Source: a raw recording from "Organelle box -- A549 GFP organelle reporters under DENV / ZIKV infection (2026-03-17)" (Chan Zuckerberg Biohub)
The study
Live A549 human lung adenocarcinoma cells, each well carrying one GFP-tagged organelle marker, were imaged in 3D every 6 h on a spinning-disk confocal in two uninfected wells, a dengue-infected well and a Zika-infected well. The collection allows organelles and cell form to be compared across these conditions.

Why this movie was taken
It is one of nine dengue fields from well C1 with this marker, and was not chosen for what it shows. Left: GFP-tagged NPM1, a nucleolus marker, as a maximum projection that may not span the whole cell depth (gamma 0.7, fixed contrast; the brightest parts can saturate). Right: label-free phase reconstructed from brightfield, one plane of the same field. Scale 0.353 µm per pixel. There are five frames, at 0, 6, 12, 18 and 24 h after the first; filming began a few hours after virus was added, dose not given. No channel reports which cells are infected. Cells can move, divide or detach unseen between frames. Bleaching, drift and focus are uncorrected. Fields of one well may overlap and are not independent replicates.

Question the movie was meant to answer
What, if anything, changes in the NPM1 signal and in the cells over 24 h in a dengue-infected well, and does it differ from uninfected or Zika-infected wells?

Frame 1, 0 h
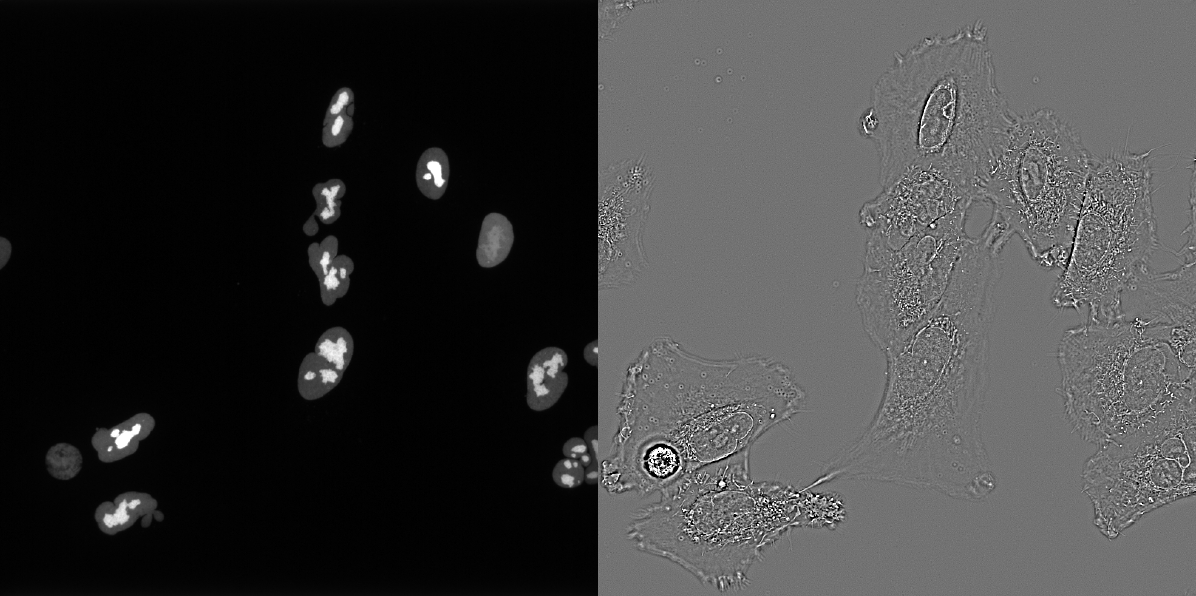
These A549 lung carcinoma cells carry GFP on NPM1, a protein concentrated in the nucleolus's outer granular component, where ribosomal subunits mature. NPM1 helps hold this liquid-like compartment together by binding ribosomal proteins and rRNA, and exchanges with a dilute nucleoplasmic pool, so its distribution reflects nucleolar organisation. In other work, nucleolar stress or entering mitosis disperses it. Dengue replicates its RNA on ER membranes, but its capsid protein can enter nuclei and nucleoli (PMC8709865), so the movie asks whether infection disturbs this compartment.

A few hours after virus was added, most nuclei hold bright, irregular, often lobed nucleoli within dimmer nucleoplasm, a pattern typical of active ribosome production, and their cells are spread and adherent with ruffled margins. One nucleus differs: NPM1 is raised about 1.5-fold in its nucleoplasm and only faintly enriched in a central patch, although its cell remains flat. Nucleolar stress or early prophase could explain this, but nuclei with similarly weak contrast are common in uninfected wells, so ordinary variation between cells could too. A small, rounded, refractile cell lying over a spread neighbour shows weak, patchy NPM1 without distinct nucleoli. At about 13 µm across it is far smaller than a rounded mitotic-looking cell in an uninfected well, about 21 µm, so it is probably dying or detached. Several nuclei are lobed or bear NPM1-containing blebs or micronucleus-like bodies; A549 cells show these without infection, so none of this yet identifies infected cells.

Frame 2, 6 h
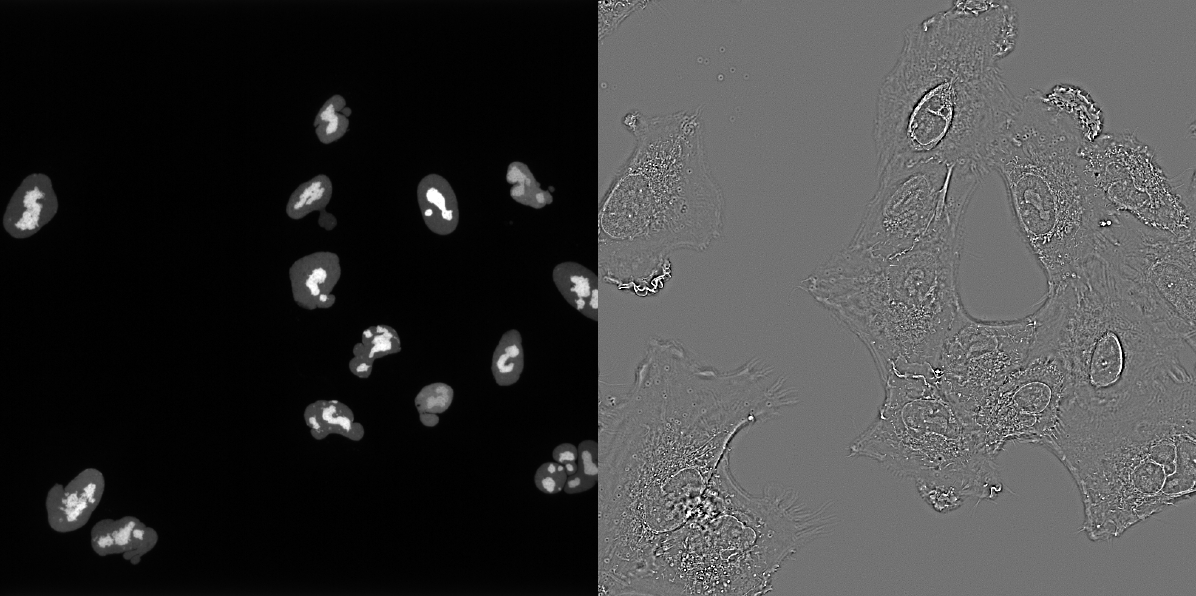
Most cells keep their nucleoli assembled while crawling and rearranging. NPM1 stays concentrated in irregular nucleolar bodies, and one nucleus still holds the same elongated nucleolus and small satellite, so there is no field-wide dispersal. Ruffled cells now border an open gap, and a cell from the left edge has moved into view, which is ordinary A549 motility.

Two nuclei show weak contrast between nucleolus and nucleoplasm. The upper, lobed and blebbed one is probably the diffuse nucleus seen earlier, about 20 µm away with the same raised nucleoplasmic NPM1 and its nucleolus partly regained. If so, a lasting trait of that cell or a slow recovery fits better than early prophase, though an unseen division could confuse the match. Stress is not needed to explain it, since such nuclei are frequent in uninfected wells. Two other nuclei carry small NPM1 foci beside their main nucleoli. These might be remnants of post-mitotic nucleolar assembly, or fragmentation.

The rounded cell's weak NPM1 signal is gone and refractile granules lie over its neighbours, favouring death or detachment over division. Dengue may contribute, but nothing here shows it.

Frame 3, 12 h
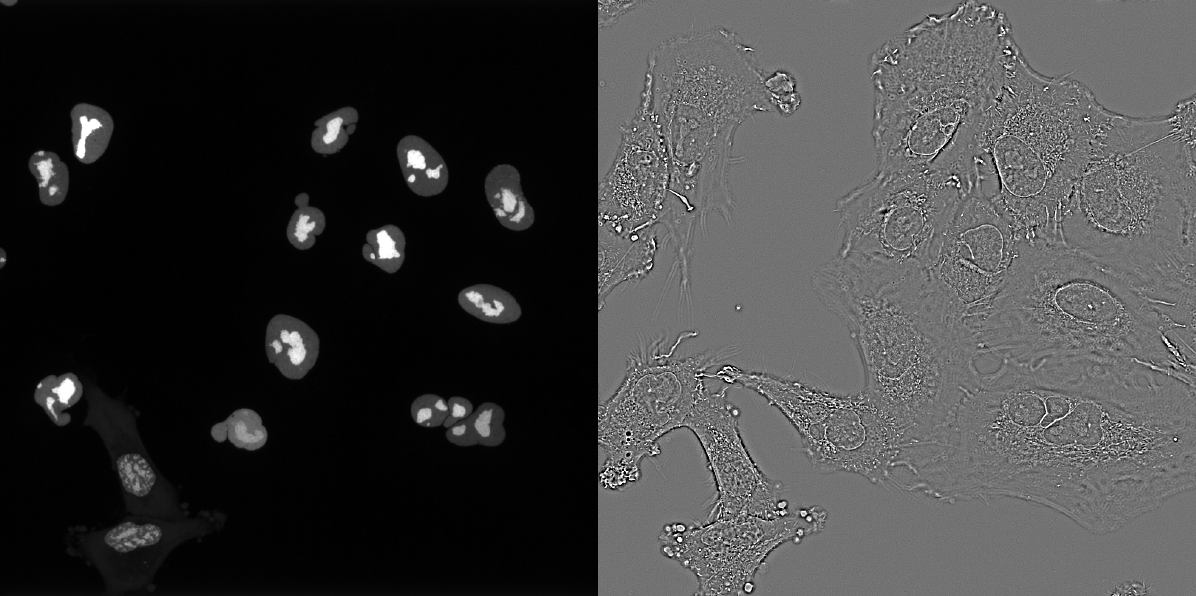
Two neighbouring cells near the edge of the group have probably just come out of a shared division and are rebuilding nucleoli. Both have a reticulated, patchy nuclear NPM1 pattern without a dominant nucleolus, plus faint NPM1 through the cytoplasm. In other work, mitosis releases NPM1 into the cytoplasm, then nuclear import and prenucleolar bodies restore it in early G1. Their nuclei match in size, about 143 µm² each against a typical 220 µm² in this frame, and each holds roughly half the NPM1 of an ordinary nucleus. With the margin blebs common as daughters respread, this supports daughters over early prophase, which would not yet leak NPM1. Uninfected wells contain the same kind of pair, so the pattern needs no virus. The division itself fell between frames.

A blebbed nucleus with weak nucleolar contrast resembles the lower of the two seen at 6 h, but that cell would have had to crawl almost 70 µm when most nuclei moved about 15 µm, so the match is a guess and persistence of its state is not established. Most other nuclei keep compact nucleoli, including each large lobe of the multilobed nucleus now fully in view. Cells have crawled in and closed the gap, so the population remains motile, with no field-wide dengue effect evident.

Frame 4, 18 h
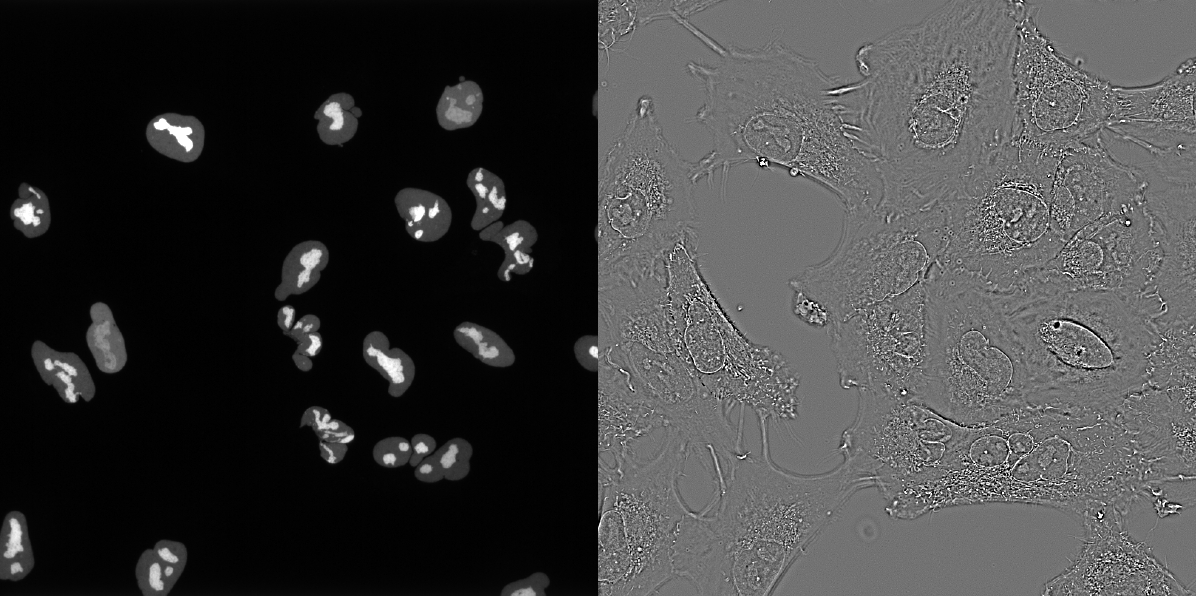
The post-mitotic reading at 12 h gains support: no cell now shows reticulated nuclei or cytoplasmic NPM1, and the nuclei nearest where the pair lay hold discrete nucleoli in flattened, less blebbed cells. If these include the same pair, six hours sufficed to import NPM1 and rebuild nucleoli, as expected in G1. Crawling makes the match uncertain.

Several nuclei are now strikingly divided into lobes, two in the middle of the sheet and one beside another lobed nucleus, most lobes carrying compact or streak-like nucleoli. NPM1 therefore still assembles where nuclear shape is abnormal. Faulty chromosome segregation in an unseen division could produce such nuclei, as could envelope deformation or arrival from elsewhere. An uninfected well holds comparably lobed nuclei, so lobing is no sign of dengue by itself. The older multilobed nucleus keeps its arrangement, so lobing can be stable here.

Two nuclei have weak nucleolar contrast. One lies in a spindle-shaped cell and bears a bleb like the nucleus at 12 h, but the distance, almost 60 µm, leaves open whether it is the same cell. Most nucleoli remain intact, with no dengue-specific change evident.

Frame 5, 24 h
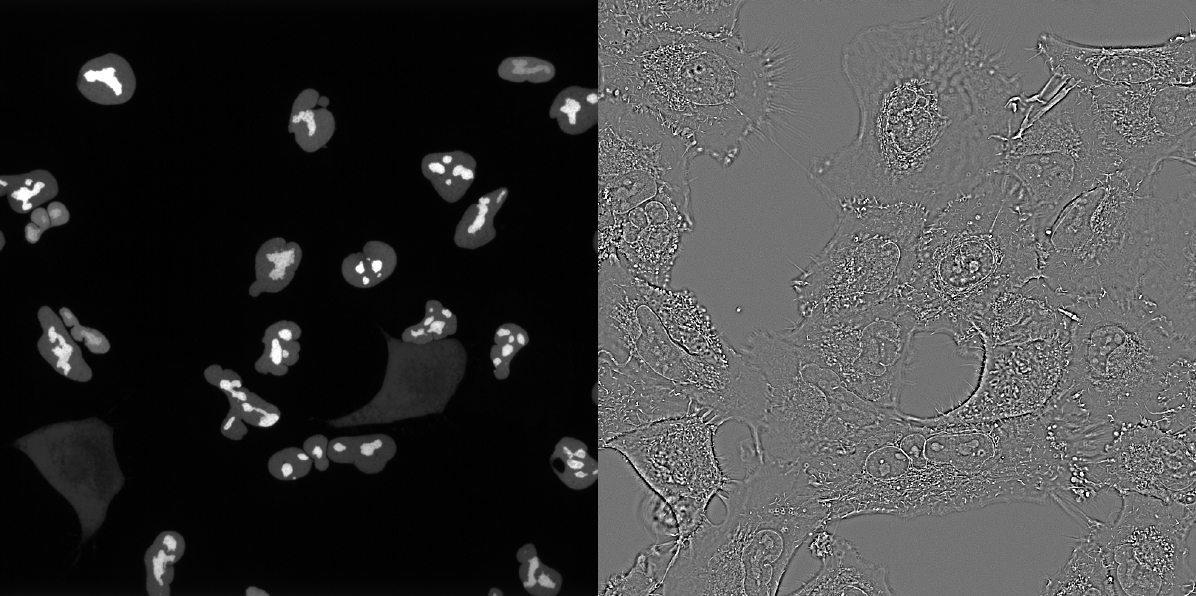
Two cells have probably entered mitosis and released NPM1 through their whole bodies. Each carries it dimly from edge to edge, slightly depleted near the centre, without nucleoli or a bright nucleus. The total NPM1 signal in each is about three quarters of that in a typical nucleus, which argues for redistribution rather than breakdown of the tag or autofluorescence. Neither shows a nuclear outline, although neighbouring interphase nuclei do, and short rod-like bodies crowd their centres, as condensed chromosomes would. In other work nucleoli disassemble in open mitosis and some NPM1 coats the chromosomes (PMC4032110); no such coat is visible here. The cells stay angular with tapered processes instead of rounding, but cells held flat can still pass through mitosis (PMC5778756), and a similar flat cell in the Zika well has an NPM1-free bar like a metaphase plate. Stress or early death with loss of the nuclear barrier remains possible, because DNA is unlabelled and neither cell can be traced to an 18 h nucleus. One borders a newly open gap.

Elsewhere nucleoli persist, so the change is confined to individual cells. The tailed nucleus and the multilobed one keep their forms. Near the left edge, a cluster of three small rounded bodies and a pinched, lobed nucleus both show weak nucleolar contrast, suggesting fragmentation, micronucleation or lobing. Nothing marks any of these states as dengue-linked.

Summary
NPM1 concentrates in the nucleolus's granular component, where ribosomal subunits mature, and exchanges with a nucleoplasmic pool, so its distribution reflects nucleolar organisation. From 0 to 24 h most cells kept bright, irregular nucleoli while they crawled, closed one gap and opened others. Nuclei in view rose from roughly 13 to over 20, through division, immigration or both, and the typical NPM1 signal per nucleus stayed within about 10%. A rounded cell at 0 h, too small for a typical mitotic cell, was no longer evident at 6 h and probably died or detached. At 12 h two neighbours had small, matched nuclei with reticulated NPM1 and faint cytoplasmic NPM1, probably just after mitosis; at 18 h no cell had this pattern, which fits nucleolar reassembly, although the pair could have moved away. A few nuclei in each frame had weak nucleolar contrast. Lobed nuclei were present from the start and conspicuous at 18 and 24 h. At 24 h two angular cells held NPM1 dimly throughout, without nucleoli or a nuclear outline, probably because they were dividing while still flat.

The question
Nucleoli persist in most cells in all five frames, so this field gives no sign of nucleolar dispersal over 24 h, and nothing in it can be assigned to dengue. Compared with two uninfected fields, two more dengue fields and one Zika field, no dengue-specific NPM1 change stands out. Weak-contrast nuclei made up about a quarter of those in the uninfected fields and about a tenth here. Pairs like the 12 h one occur in uninfected wells too. Strongly indented or lobed nuclear outlines at 18 to 24 h ranged from about 7 to 32% in the uninfected fields, 24 to 41% in the three dengue fields and were about 48% in the Zika field, but touching nuclei inflate these counts and fields vary widely. The Zika field also held nuclei broken into many NPM1-bearing fragments, which this field lacks. With one well per virus, unmarked infection, unknown dose, six-hour gaps and some saturation, a small or late effect is not excluded.

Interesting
1. Two cells at 24 h seem to divide without rounding. A similar flat cell with a plate-like NPM1-free bar appears in the Zika field, while an uninfected field shows a rounded mitotic-looking cell. The numbers are far too few to link flat division to infection. I am fairly confident of the NPM1 redistribution and moderately confident of mitosis; loss of the nuclear barrier in a dying cell is the rival. A DNA dye imaged every 5 minutes, with phospho-histone H3, a caspase dye and dengue NS3 staining, would decide.

2. One multilobed or multinucleated cell, apparently followed from the right edge at 0 h to 24 h, kept nucleoli in its main bodies. Each may therefore carry active rDNA and import NPM1. I am fairly sure of the match. Lamin staining, rDNA FISH and EU labelling would test this. Lobed nuclei in an uninfected field show that infection is not required.

3. Weak-contrast nuclei recur, and their abundance without virus points to ordinary variation, such as in tag expression or rRNA synthesis, rather than dengue. I am fairly confident they are not a dengue marker, but not of their cause. EU labelling with fibrillarin, endogenous NPM1 and viral-antigen staining would distinguish the options.

